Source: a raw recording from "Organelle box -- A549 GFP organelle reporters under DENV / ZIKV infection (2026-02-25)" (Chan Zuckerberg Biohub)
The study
Live A549 human lung adenocarcinoma cells, each well carrying one GFP-tagged organelle marker, were imaged in 3D every 6 h on a spinning-disk confocal in two uninfected wells, one Dengue-infected well and one Zika-infected well. The collection allows organelles to be compared over time with and without infection.

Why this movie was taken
It is one uninfected control field (well A1) among 36 fields with this marker; nobody chose it for what it shows. Left panel: GFP-tagged EDC4, a P-body marker, shown as the archive's maximum projection, which may not span the cells' whole depth. Right panel: label-free phase, one plane, same field. 0.352 µm per pixel. Only 4 frames, at 0, 6, 12 and 18 h after the first; cells can move, divide or detach unseen between them. Filming began a few hours after virus was added to the infected wells; this well received none. GFP is reduced in size and shown at fixed contrast with gamma 0.7, so the brightest parts can saturate. Bleaching, drift and focus are not corrected. No nuclear or membrane channel is shown.

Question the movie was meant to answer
Without virus, how do the GFP-EDC4 signal, its distribution in the cells, and the cells' shape, number and arrangement compare across the four time points?

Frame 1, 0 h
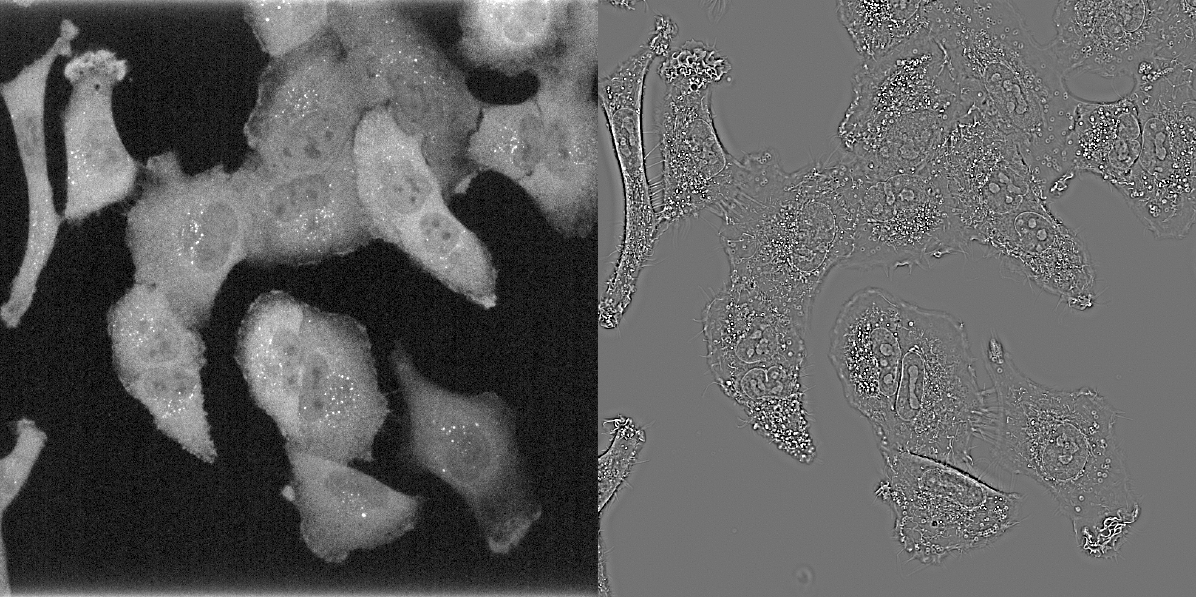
These A549 lung carcinoma cells carry GFP on EDC4, the scaffold that helps couple the decapping enzyme DCP2 to its activator DCP1. From other work, EDC4 concentrates in P-bodies, membraneless condensates of untranslated mRNA and decay factors that exchange with a soluble pool. P-bodies change in number and size with translation, stress and cell cycle, and flaviviruses can perturb them. This uninfected well shows how much they and the cells change over 18 h without virus.

At this first time point, most EDC4 appears to be in the dispersed pool: GFP fills each cytoplasm, while small puncta, probably P-bodies, cluster mostly beside the nucleus. Some puncta lie in granule-rich cytoplasm in phase, so autofluorescent vesicles could contribute. Nuclei are only slightly dimmer than cytoplasm, and nucleoli stand out as darker still, suggesting some nucleoplasmic signal, although the projection may add overlying cytoplasm. Diffuse signal varies between cells, reflecting expression, thickness or both.

The cells are subconfluent and look healthy: they form a loose, spread island with open substrate around it, and nuclei and nucleoli are intact. Several are elongated, and two carry folded, ruffling membrane at one end, consistent with motility. No cell is clearly in mitosis, but closely paired cells may be recent sisters.

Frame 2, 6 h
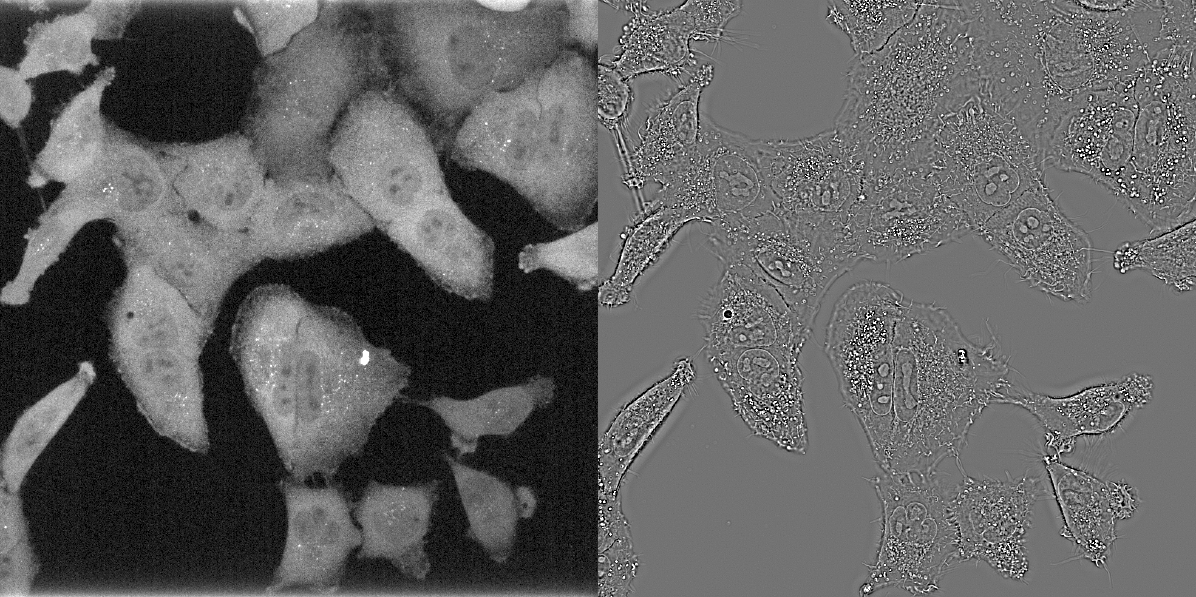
The population is proliferating and rearranging while EDC4 stays mostly dispersed. Below the persistent side-by-side pair, one cell has been replaced by two smaller ones. Nearby, the dim ruffling cell has likewise been replaced by two small, similarly dim cells tapering toward each other's neighbourhood. Both replacements probably reflect division during the unseen 6 h, although migration could mimic it. The possible daughters near the ruffling cell's old site carry ruffles or blunt protrusions, so they already look motile, and the island has also gained or rearranged cells on its left side. There, a rounded cell cut by the view's border stays tethered by thick strands; mitotic rounding is possible, but no chromosomes can be made out.

Prominent puncta drop to roughly half their earlier number, while the diffuse pool keeps its brightness, so uniform bleaching cannot explain the loss. P-bodies dissolve before mitosis and re-form from late cytokinesis, leaving daughters with fewer (PMC3534667), which could explain small puncta in new daughters. Yet puncta also weaken in cells that did not divide, including the pair's right-hand cell, though not clearly in its left-hand one. Partial P-body dissolution or a slight focus change could do this. The large saturated body in the pair's right-hand cell matches a dark granule in phase, so it is probably debris or an autofluorescent inclusion rather than a P-body.

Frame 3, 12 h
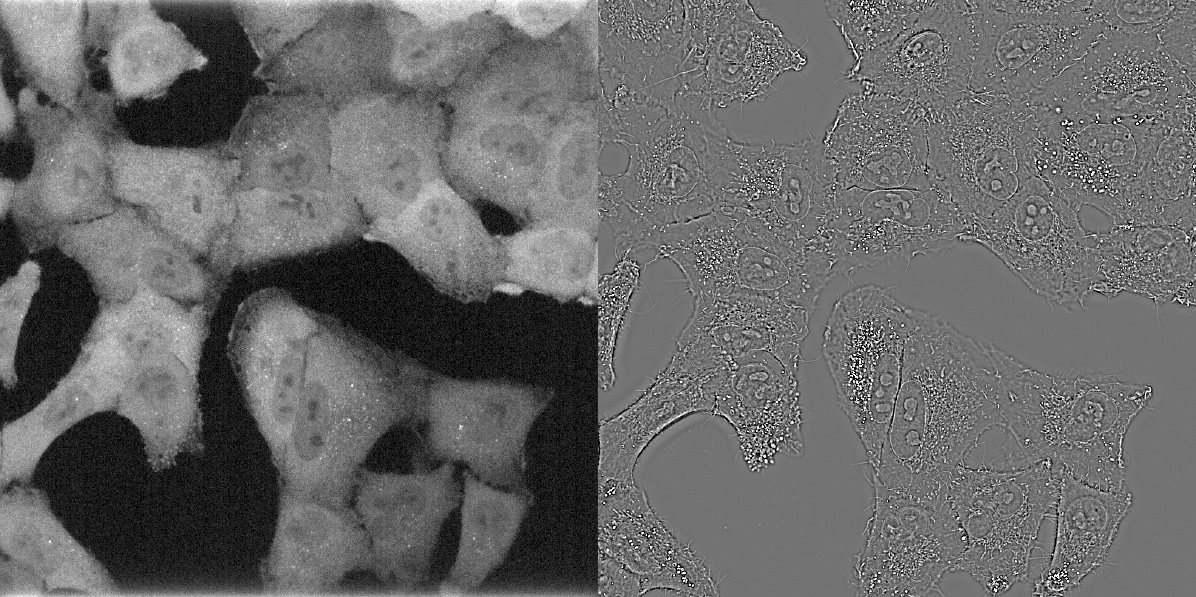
The cells are spreading and joining, turning loose clusters into a more continuous sheet: they now cover about 62% of the field, against 49% at 6 h. The four possible daughters around the persistent pair remain, but have broadened and now touch one another and the pair, enclosing small patches of bare substrate. The two near the ruffling cell's old site have largely lost their blunt, ruffled ends, consistent with post-mitotic respreading and contact-limited protrusion. On the left, cells have also flattened against neighbours along clearer boundaries, while an elongated cell from below now reaches the island. On the right, the bright cell that was extending a blunt end toward the island has probably joined it, and phase shows two nuclear outlines there. Some apparent gain in cells could be immigration rather than division; none is clearly mitotic.

EDC4 remains mainly cytoplasmic and diffuse. Fine puncta persist in the pair and several island cells, but prominent ones are somewhat sparser again. The diffuse pool is almost as bright as before, so smaller P-bodies, cell flattening or a changed focal depth fit better than uniform bleaching. The saturated body in the pair's right-hand cell is gone, which fits debris or a transient inclusion but does not identify it. Nuclei and nucleoli still look intact.

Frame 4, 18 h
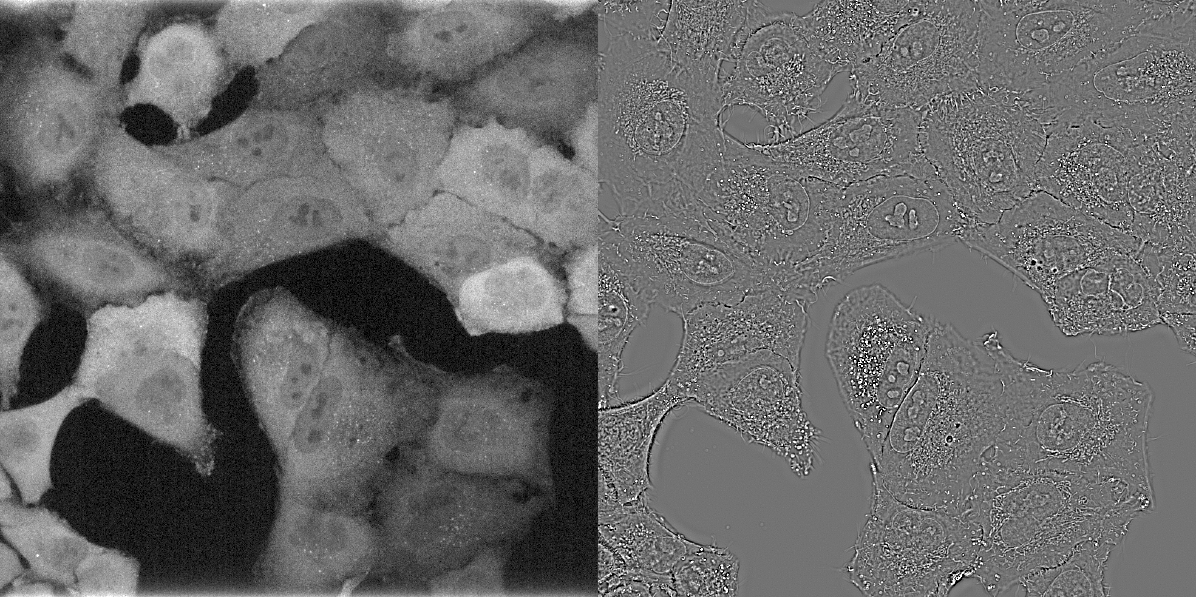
The cells keep closing ranks without EDC4 visibly changing its basic distribution. Below the persistent pair, neighbouring cells have spread over nearly all of the two bare patches they enclosed at 12 h, leaving a sliver beside the pair, and the right-hand cell has pushed a broad, dim, probably thin lamella outward. At upper left, cells have narrowed the large gap around the bright cell. The wide channel between the island and the pair's cluster stays open, so closure is local, although a new small ruffled protrusion now points into it.

At upper right, two similar cells lie side by side where two neighbouring nuclei, one flanked by granules, were seen at 12 h, so rearrangement of the same cells is enough to explain them. Below them, a compact, bright body sits at the free edge. Phase resolves two closely apposed nuclear outlines in it, and GFP shows no boundary between them, so it may be a binucleate or lobed-nucleus cell or two tightly packed sisters. Greater thickness probably adds to its brightness, as spreading may dim others.

Fine puncta persist at about their 12 h number. Over 18 h, these control cells proliferated (probably), moved and flattened while EDC4 stayed largely diffuse. Prominent puncta fell to under half their starting number, mostly in the first 6 h; uniform bleaching does not explain this, but focus or flattening might.

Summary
EDC4 scaffolds mRNA decapping and, from other work, exchanges between a soluble pool and P-bodies. Throughout these 18 h the diffuse cytoplasmic pool dominates, and nucleoli stay darkest. At 0 h many cells also hold distinct puncta, often beside the nucleus. By 6 h prominent puncta are about half as many, and at 12 and 18 h fine ones persist without marked assembly or complete loss.

Meanwhile the population fills in, from about 44% to 65% of the field. Between 0 and 6 h, two cells near the persistent pair are each replaced by two smaller ones, probably through division. By 12 h these four have broadened and joined each other and the pair. By 18 h they have covered nearly all of the bare patches they enclosed, and the loose island has become a more continuous sheet. Such a change from ruffled, motile cells to flattened neighbours fits post-mitotic respreading and contact-limited protrusion. The pair itself keeps its arrangement throughout. No death or clear mitosis is visible at the sampled times, though a rounded cell at the view's border at 6 h could be dividing.

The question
The movie answers this partly. All four frames show that, without virus, EDC4 stays mainly diffuse and cytoplasmic while cells become more numerous in view, flatter and better connected. Comparing 0 with 6 h best supports probable divisions; 12 and 18 h show spreading and gap closure. Entry from outside the field could account for some of the gain.

Puncta are clearest at 0 h and weaker afterwards. The typical diffuse signal falls only about 9% over 18 h, so uniform bleaching cannot explain their loss of contrast, but slight defocus, flattening and incomplete projection still prevent reading it as P-body loss. Three other uninfected fields, two of them from a second well, show the same decline in puncta and rise in cell cover, so both belong to the control baseline. Brightness differences between cells do not measure EDC4 abundance, and these fields from two wells are too few to set the normal range. No infected field is compared here.

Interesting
1. Puncta fade most between 0 and 6 h, also in undivided cells such as the pair's right-hand one, so passage through mitosis cannot explain all of it; its left-hand neighbour does not clearly fade over that interval. P-bodies may be relaxing after handling stress. Confidence is low: a small focus change or fading autofluorescence could do the same. Full z-stacks, unlabelled cells, a single-exposure control and DCP1A co-staining would test this.

2. The pair stays together without visible division while neighbours probably divide. Its left-hand cell also stays rich in phase granules. The persistence is clear, but 18 h may be only part of a cycle, so arrest is a guess. Longer imaging with FUCCI, plus lipid-droplet and lysosome dyes, would test cycle state and granule identity.

3. Small gaps close, yet the channel between the pair and the island stays open, bordered by smooth, concave island edges at 12 and 18 h. In other epithelia concave edges move by purse-string contraction and convex ones by crawling (PMC12527913), so actomyosin tension may hold these edges while spreading proceeds elsewhere. Confidence is moderate for the pattern, low for the cause. Live F-actin imaging every few minutes, with laser cuts or myosin inhibition, would test it.

